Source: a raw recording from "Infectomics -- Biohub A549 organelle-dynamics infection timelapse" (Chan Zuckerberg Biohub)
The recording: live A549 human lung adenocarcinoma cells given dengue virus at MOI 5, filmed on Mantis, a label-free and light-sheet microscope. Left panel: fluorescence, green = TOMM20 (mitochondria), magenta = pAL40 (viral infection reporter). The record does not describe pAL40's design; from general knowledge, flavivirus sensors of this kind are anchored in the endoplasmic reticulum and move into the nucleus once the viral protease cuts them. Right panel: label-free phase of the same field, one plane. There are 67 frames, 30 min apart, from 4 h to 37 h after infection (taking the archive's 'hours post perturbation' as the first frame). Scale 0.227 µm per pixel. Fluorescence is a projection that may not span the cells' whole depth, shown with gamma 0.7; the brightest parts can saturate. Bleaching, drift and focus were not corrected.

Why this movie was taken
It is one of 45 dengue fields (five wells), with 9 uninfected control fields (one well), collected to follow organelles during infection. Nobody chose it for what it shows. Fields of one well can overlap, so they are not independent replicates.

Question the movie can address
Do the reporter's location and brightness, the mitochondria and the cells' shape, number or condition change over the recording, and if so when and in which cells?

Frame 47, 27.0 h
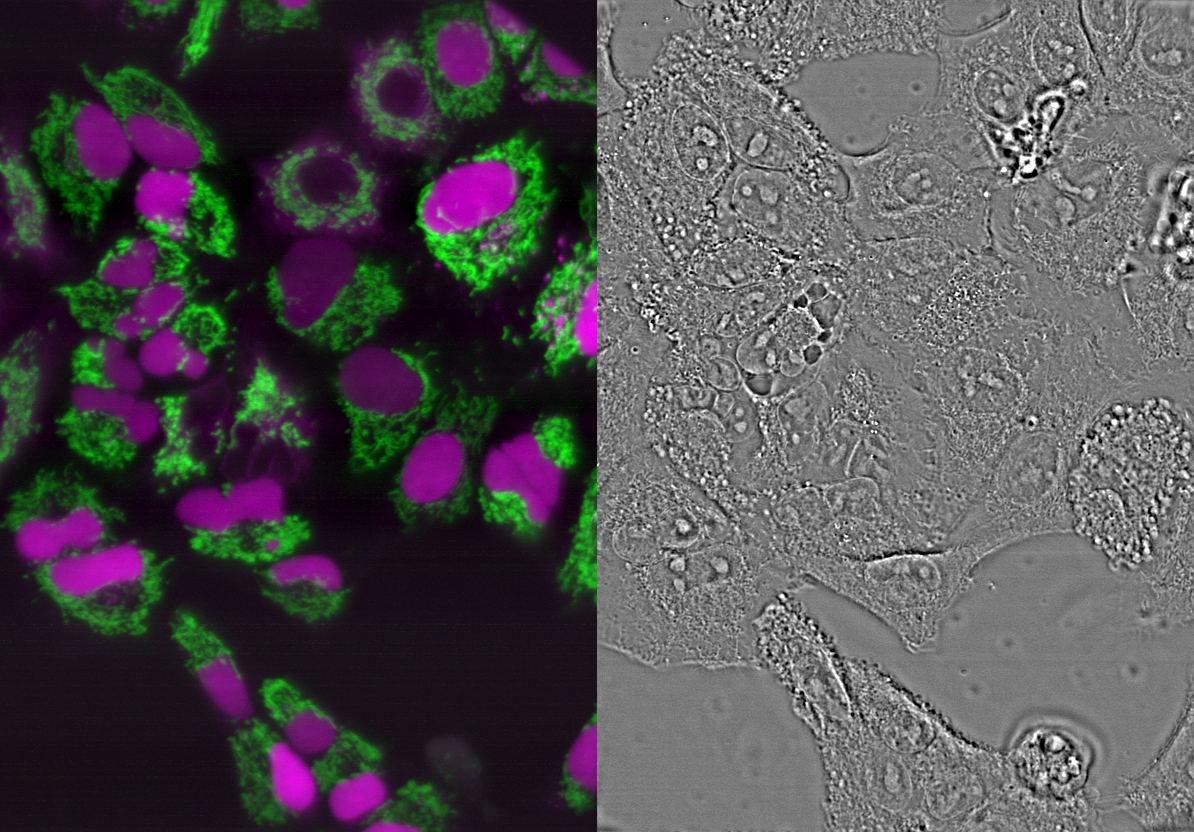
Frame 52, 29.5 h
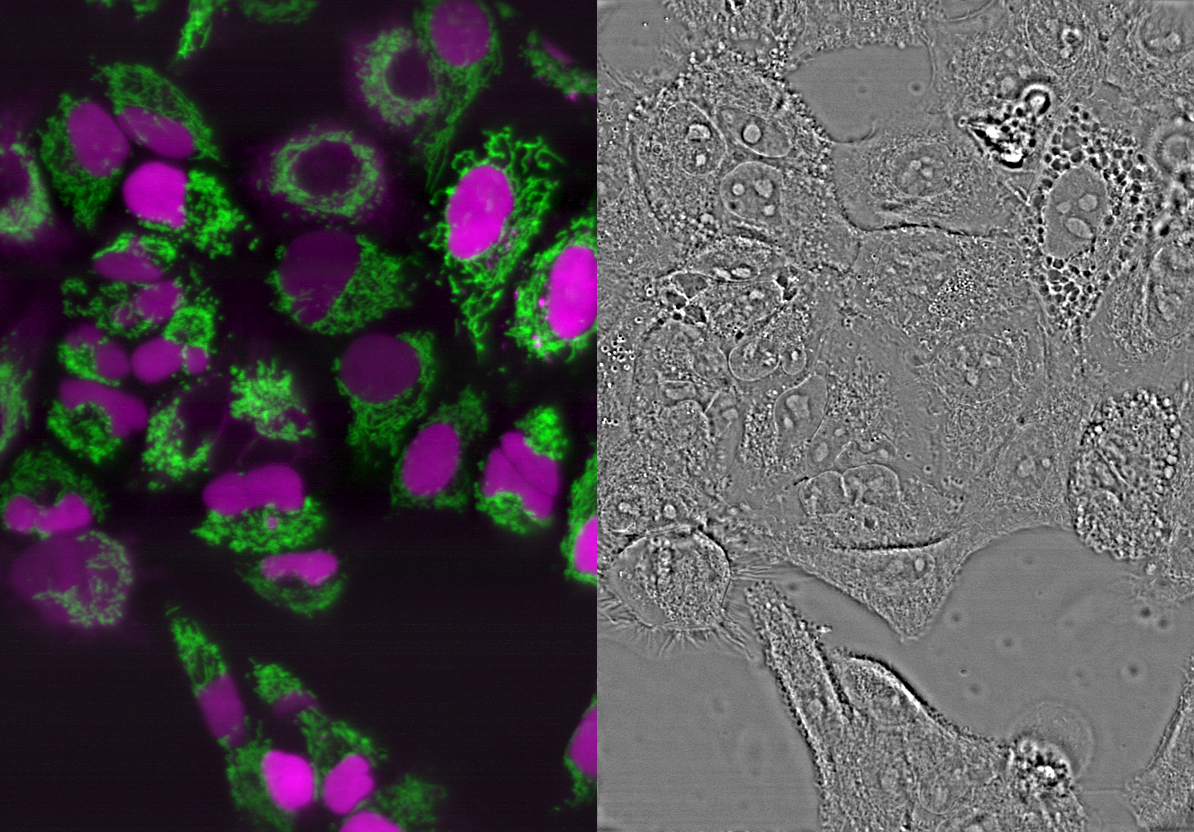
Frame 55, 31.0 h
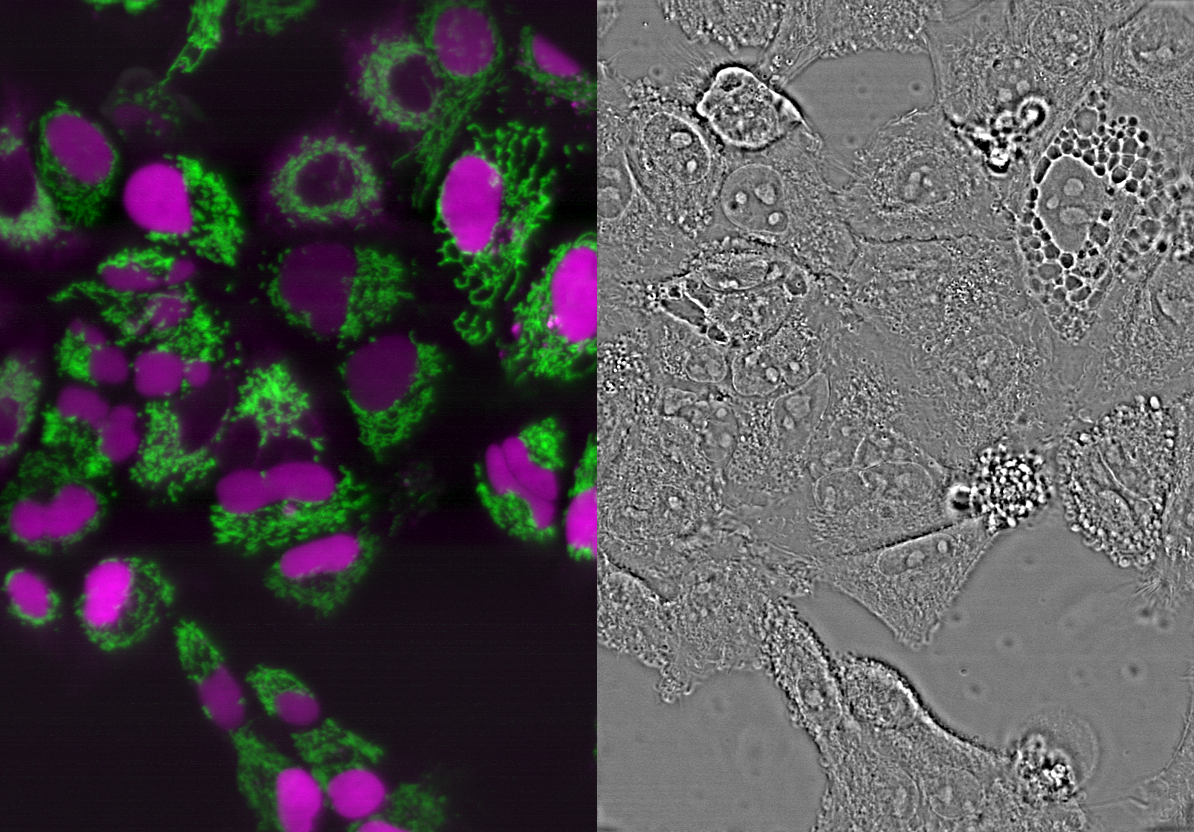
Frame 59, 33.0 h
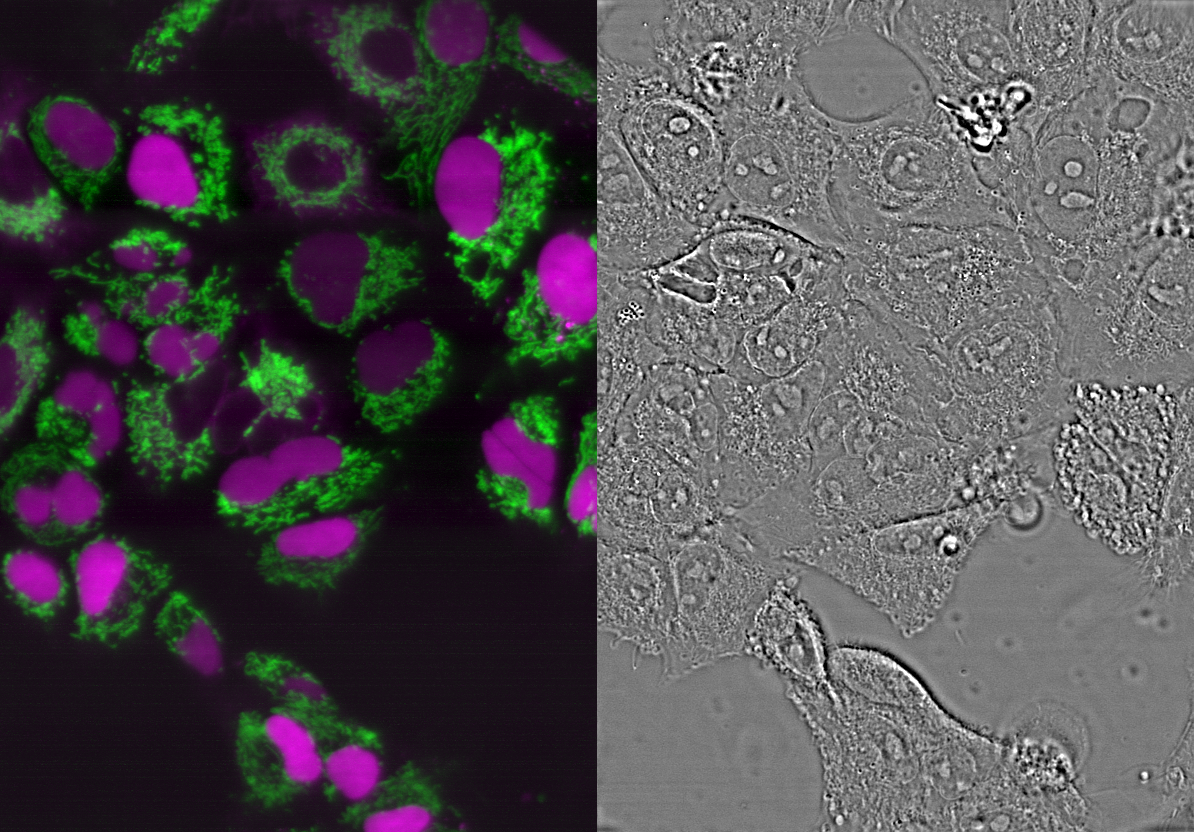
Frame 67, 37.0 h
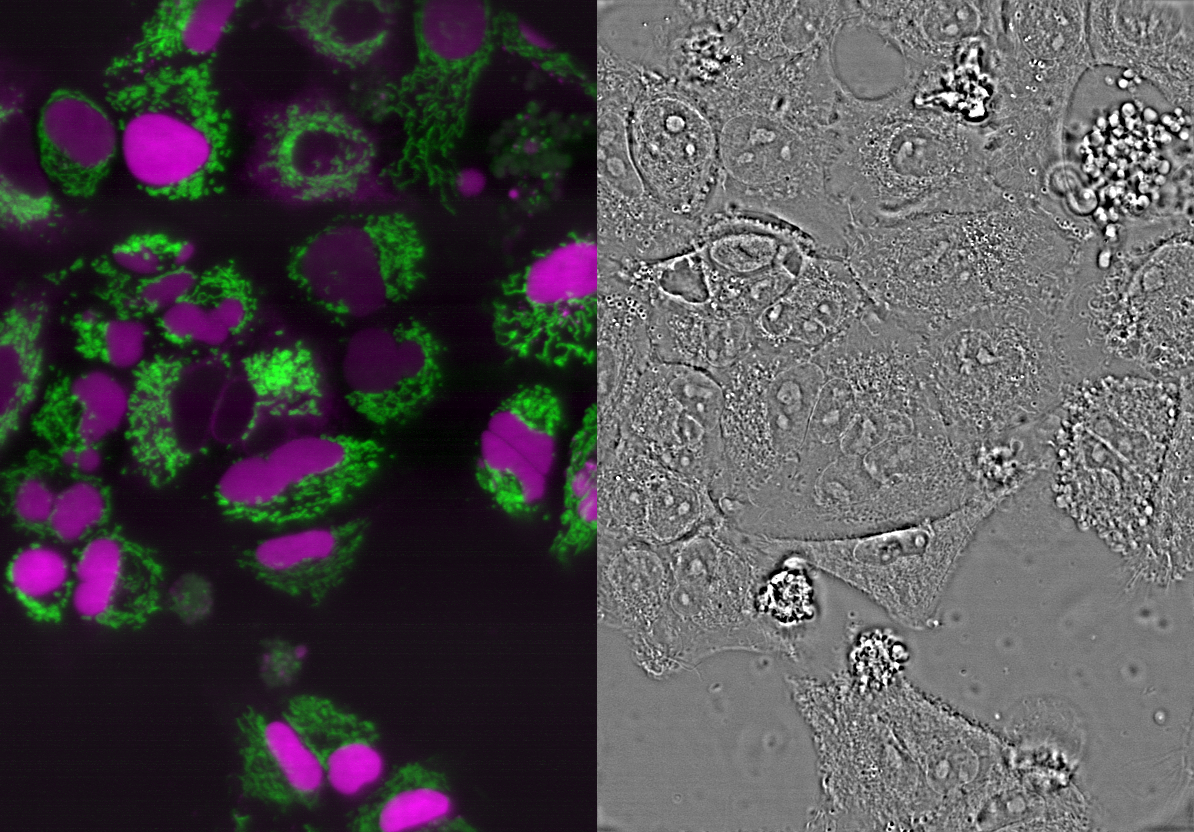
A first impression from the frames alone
A foam of vacuole-like bodies forms, clears within hours, and the cell dies about three hours after clearing. Frames: bodies appear about 28.5 h, pack into a foam by 30-31 h, shrink by 32 h and have nearly gone by 33 h. The cell is flat with nucleoli at 33-35 h, then blebs and breaks up at 36-37 h. Knowledge: ER-derived vacuoles with paraptosis-like death are reported for Zika, but as a route to death. Inference: reversal followed by delayed death suggests a stress episode that resolves without rescuing the cell, perhaps swollen endosomes or ER that empty. Single-time-point imaging would miss it.

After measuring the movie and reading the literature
Transient foam of vacuoles in dengue-exposed cells
In dengue-exposed lung cells, a foam of fluid-looking bubbles can fill a cell and vanish within hours; of three cells followed through complete clearing, one died about three hours later and two were still intact 7 and 10 hours later.

What cannot be settled comes first. There is no endosome, lysosome, ER or dextran marker, so the compartment and cause are untested. There is one control well, and no blind census of vacuolated and other cells.

What is seen. A bright reporter-positive A549 cell in dengue well B3 fills with dark, smooth, bright-walled bodies at 28.5-31.5 h and is clear by 33.5 h. Detected bodies rise from 1 at frame 49 to 23 at frame 56 and fall to 2 at frame 60, while median diameter grows from about 1.7 to 2.5-2.9 um. Mitochondria are pushed into strands curving round the bodies and regroup as they clear. Because projected mitochondria and the single phase plane agree, and the nucleus stays sharp, a focus change is unlikely. The cell then stays flat until 35.5 h and blebs apart at 36-37 h. The reader's description and timing hold.

Repeats. Vacuolated cells occur in 3 of 3 other dengue movies, from three wells. I followed nine vacuolated cells by eye. Three cleared completely: the B3 index, which died 3 h later; an A3 cell, intact 7 h later; and a B4 cell, intact 10 h later. One A4 cell nearly cleared. Three died without full clearing, and two still held vacuoles when the film ended. Clearing therefore repeats; death 3 h later does not, being 1 of 3. But 4 of 9 died, so vacuolation may well raise the risk of death. The B4 survivor's mitochondria fragmented later, and both survivors may have died after the film.

Controls. Two uninfected fields of one well show no comparable foam by eye. My automatic measures give no support: one missed a visible A3 foam, and the other ran higher in controls. The link to infection is therefore suggestive.

Reading. Reversal and rounding fit swollen endosomes, lysosomes or macropinosomes somewhat better than terminal ER dilation; this is inference. The nearest paper opened, on BK polyomavirus, reports transient endo-lysosomal vacuoles with little impact on death, favouring neighbours of lysed cells. The index cell also lies by dead-cell debris, an untested parallel. What is left as new is the single-cell clearing and mixed fate in dengue-exposed A549 cells. The record has no paper, and the recalled Zika vacuolization paper could not be opened, so novelty is held low. Next: dextran, LAMP1 and ER-lumen markers, more control wells and fate-matched counts.

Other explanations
1. Dilated ER, paraptosis-like. For: dengue remodels the ER (knowledge); bodies lie round the nucleus. Against: 3 of 9 clear fully; no reporter rim by eye, a weak test as the reporter is mostly nuclear. About 30%.
2. A stage of dying. For: 4 of 9 followed cells died, 3 of them without full clearing, and the index 3 h after it. Against as an obligatory stage: 2 of 3 fully cleared cells intact 7 and 10 h later; they may still have died after the film. Obligatory stage: about 15%. Raised risk of death: untested, plausible.
3. Uptake of fluid or debris from a dying neighbour. For: index cell lies beside old debris; BK polyomavirus vacuoles favour neighbours of lysed cells. Against: debris is common late in dengue fields; proximity not measured. About 25%, overlapping the preferred reading.
4. Lipid droplets. Against: dark in phase, lost within hours. Under 5%.
5. Gaps or folds between cells. Angular pockets in A4 may be gaps, which would reduce the nine. Not the index cell, whose mitochondria are displaced. Under 5% for the index.
6. Focus change. Under 5% for the index; not excluded for A3 cell 1.
7. Light, medium, well or reporter stress. Controls filmed alike and cells vacuolate singly; but one control well, so a well effect is not excluded. About 15%.
Probabilities overlap across cause, compartment and fate.

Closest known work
PMC11581322 is the nearest paper opened (passages): BK polyomavirus causes transient vacuoles in kidney cells, endo-lysosomal by dextran, Rab7 and LAMP1, ER-negative, with little impact on cell death and focused on neighbours of lysed cells. Same: transient, only some cells, reversible. Differs: DNA virus, primary kidney cells, massive particle uptake, vacuoles lasting up to about a day, markers used. Left as new: single-cell clearing in dengue-exposed A549 within about 2-5 h, with mixed fate.
PMC7212415 (abstract only): fish nodavirus vacuoles fuse, enlarge and are lysosomal, with increased death; clearing not described in abstract.
PMC8121593 (abstract only): dengue exposure vacuolates blood monocytes without further replication; no single-cell time course in abstract.
PMC10803372 (abstract only): drug block of PIKfyve gives rapid, reversible vacuolation.
PMC9267113 (abstract only): drug-induced methuosis in A549.
Zika massive vacuolization with paraptosis-like death: recalled; PMC5470047 tried and not in the open collection, so untested. It is the main novelty risk.

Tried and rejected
Measurements that went against the reading: (a) the whole-field counter does not separate dengue from control; clusters of 6 or more bodies occur in B3, A4 and B4 and in neither control, but the visible A3 foam reached only 5, the same as control A2_002001 (frame 58), so its silence in controls is weak. (b) A tile measure of dark pixels ran the opposite way: control medians 19.6-19.8, dengue 17.5-18.7. (c) 4 of 9 followed cells died. (d) The B4 survivor's mitochondria later fragmented. (e) No mitochondrial holes in A3 cell 1. Control absence rests on eye review of every second frame from 38 and sparser earlier ones at whole-field size; small or brief foams could be missed. Index-box contrast is contaminated by debris and by deaths at frames 41-47 and 65-67. Clearing then death at 3 h as a rule was rejected: 1 of 3 fully cleared cells. Not run, calls exhausted: blind census, proximity to debris, reporter rim profile, earlier control frames at full size. A first script failed on an import.

